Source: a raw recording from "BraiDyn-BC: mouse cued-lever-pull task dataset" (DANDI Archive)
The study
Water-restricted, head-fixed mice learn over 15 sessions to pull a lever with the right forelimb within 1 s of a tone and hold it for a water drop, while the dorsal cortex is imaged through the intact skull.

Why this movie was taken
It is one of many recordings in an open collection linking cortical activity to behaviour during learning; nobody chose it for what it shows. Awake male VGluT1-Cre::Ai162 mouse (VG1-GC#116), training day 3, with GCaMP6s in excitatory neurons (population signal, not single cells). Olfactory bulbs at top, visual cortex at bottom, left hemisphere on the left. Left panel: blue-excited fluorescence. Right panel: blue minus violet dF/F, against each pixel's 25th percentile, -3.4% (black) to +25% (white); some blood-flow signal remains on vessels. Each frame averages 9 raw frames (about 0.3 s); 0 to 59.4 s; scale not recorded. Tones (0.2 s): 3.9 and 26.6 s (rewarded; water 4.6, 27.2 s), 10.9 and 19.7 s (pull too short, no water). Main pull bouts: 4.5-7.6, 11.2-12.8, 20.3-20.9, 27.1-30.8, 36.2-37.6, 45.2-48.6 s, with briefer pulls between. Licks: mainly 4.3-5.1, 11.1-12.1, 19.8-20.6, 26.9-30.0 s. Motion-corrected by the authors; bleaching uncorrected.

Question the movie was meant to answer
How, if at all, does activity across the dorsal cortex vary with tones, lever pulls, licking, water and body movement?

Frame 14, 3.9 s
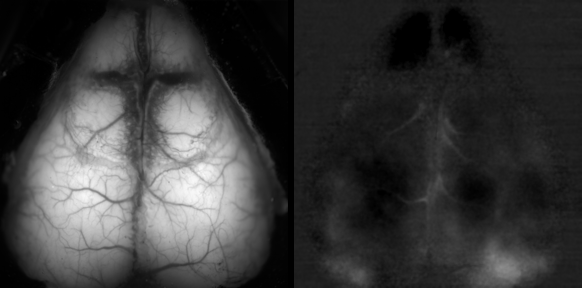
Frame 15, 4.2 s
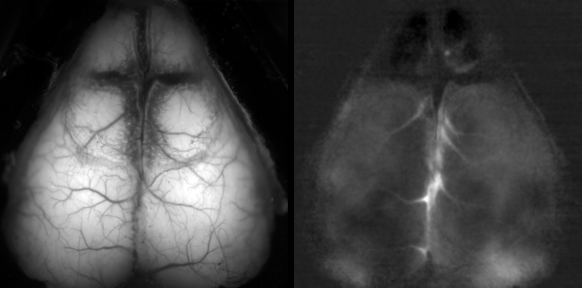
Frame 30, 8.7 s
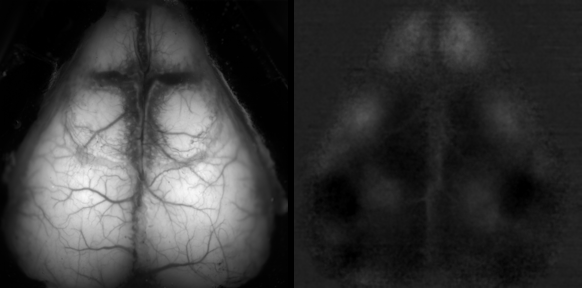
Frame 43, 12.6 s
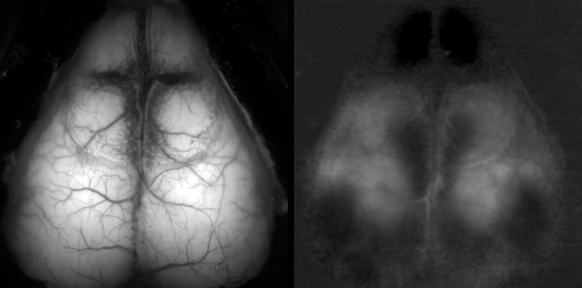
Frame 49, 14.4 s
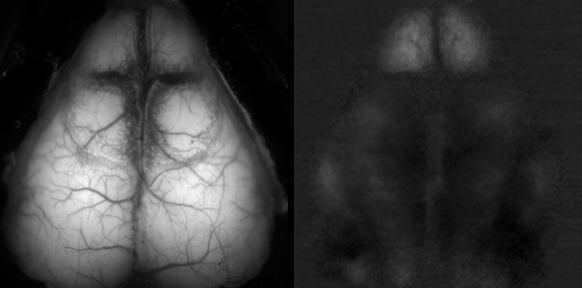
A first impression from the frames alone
Somatosensory activity may repeatedly hand over to posterolateral cortex along a diagonal band. At 23.7 s, just after a brief uncued pull, a continuous oblique band joins each medial somatosensory patch to posterolateral cortex, almost mirror-symmetric. By 25.2 s the medial end is below baseline and only the lateral rim is active. A weaker version follows another pull: a band at 37.2 s, then lateral foci at 39.0 s. At 1.5 s, after the 0.6 s burst, the left side again looks diagonal. The notes describe 'shifts' between areas but not a shared path. Known work shows that waves and ordered sequences cross mouse cortex; a post-movement wave here is my inference. One area decaying while its neighbour independently rises would also look like this at 0.3 s.

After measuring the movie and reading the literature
A brief back-of-brain handover, not a repeatable wave
After one brief lever pull, activity in the mouse's body-sense cortex faded on both sides as cortex further back lit up, but across six movies the reverse order was equally common, and images averaged over 0.3 s cannot tell two regions taking turns from a very fast wave.

The tests that would settle this could not be run: 30 Hz frames, the violet channel alone, pupil or video, and an atlas overlay. Averaging nine raw frames, plus slow GCaMP6s, could turn a fast wave into an apparent switch, and could equally blur two separate areas into a band.

The first reader saw activity pass from medial body-sense cortex to posterolateral cortex along an oblique band. One of the three cited episodes shows this fully on both sides. Around the brief uncued pull at 22.8-23.2 s, medial somatosensory patches brighten, a limb reaches posterolateral cortex, and within about a second the medial patches are at or below baseline while lateral areas peak at about 12% (left) and 11% (right). Raw blue fluorescence shows the same time course, so violet subtraction did not create it.

At this episode the brightest point jumps from end to end in one frame on both sides, and most cortical pixels peak at frames 78-79 or at frame 82. The late group is nearly all posterior cortex plus a medial frontal/retrosplenial strip, much wider than a band. In simulations, waves lasting 0.9 s or more almost always glide (237 of 240 runs), but a 0.3 s wave never does and a 0.6 s wave often jumps. So a slow wave is unlikely here and a fast one stays open.

Repetition fails. Over six movies and twelve hemisphere traces, medial-then-lateral and lateral-then-medial pairs are equal, 59 and 59, and no trace beats circular shifts. Pull-offset averages in three movies of this mouse peak within about a frame of each other. Against my reading: the main movie alone runs 7 forward to 0 backward, with marginal lag asymmetry; 5 of 22 crossings pass through the middle; left peak times are graded; and a fixed mixture of both ends fails to predict the right midpoint.

The diagonal shape recurs in 3 of 5 other movies, including another mouse at rest, where it stands lit along its length. That it is a parietal or rostrolateral strip is inference.

The source paper supplies a plausible background: somatomotor areas follow the lever, and retrosplenial, auditory and visual areas follow pupil. Two differently driven groups could give an apparent handover when the second outlasts the first, but this cause is untested. Forepaw-related motifs, including propagating ones, are already described. What remains is one clear episode, best read as fixed territories taking turns (about 65%).

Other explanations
(1) Wave or relay faster than about 0.6 s, about 20%. FOR: it would jump at this sampling; graded left-side peak times; 5 of 22 crossings pass through the middle; main movie 7 forward against 0 backward. AGAINST: right midpoint (about 4-5%) stays well below both ends; no forward bias over six movies (59 against 59).

(2) Slow wave of 0.9 s or more along the band at 23.7 s, about 3%. AGAINST: peak jumps on both sides, where simulated slow waves almost always glide.

(3) Separate middle (parietal) area as a real third source, about 10%. FOR: the right-side mixture failure; the recurring diagonal map. AGAINST: it did not lead the path in any of the 3 crossings in the main movie.

(4) Blood flow or motion, about 2%. FOR: vessels flash at f76-77. AGAINST: the band is off the vessels and present in raw blue. Violet alone untested.

(5) A step after every pull: not supported. Pull-offset averages (12, 11 and 17 offsets in three same-mouse movies) have medial ROIs peaking 0-1 frame and lateral ROIs 0-1 frame after offset. FOR: lateral lags by one frame in some traces, and main-movie lag asymmetry is marginal (p 0.048, 0.049, uncorrected). AGAINST: asymmetry p 0.19-0.87 in the other two.

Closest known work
Nearest opened: PMC12307678 (source; opened in part). Same: somatomotor areas follow the pull, posterior areas follow pupil. Left as new: only one resolved bilateral episode and a recurring diagonal shape.

PMC12871110 (opened by keyword). Same: recurring wide-field motifs in mice making spontaneous forepaw movements, including somatosensory-motor propagation, parietal/retrosplenial and visual motifs. Differs: the propagation described runs lateral to medial; Shank3 mutants.

PMC8385384 (opened by keyword). Same: regions activate transiently and sometimes in spatial succession; notes that PCA/NNMF represent translation poorly. Differs: no such diagonal in the passages read.

PMC10120783 (opened by keyword). Same: cortex-wide changes after movement stops. Differs: locomotion; secondary motor cortex stays raised.

PMC5328594 (opened by keyword). Same: areas co-activate in motifs attributed to cortical connections. Differs: spike-triggered maps.

PMC5550430 (abstract only). Seizure and interictal events start as standing waves; different condition.

PMC3928052 (tried, recalled as Mohajerani 2013): not in the open collection.

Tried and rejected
- First path coordinates were about 15 px too low (sheet title offset missed); redone (then 14).
- Two-component variance dropped as a discriminator.
- Band map explained by early and late maps, R2 0.76, but ordinary frames score a median 0.75: uninformative.
- Seed lag maps in six movies: mostly zero lag over somatosensory cortex; one-frame resolution makes this weak. Main does show small +1-frame patches in left posterior cortex, and rec_16130740 in posterolateral cortex.
- Lag from each medial peak to the next lateral maximum was superseded by pair counts with circular shifts.
- My earlier statement that jumping argues against a wave was too broad: simulation shows it excludes only waves of about 0.9 s or longer.

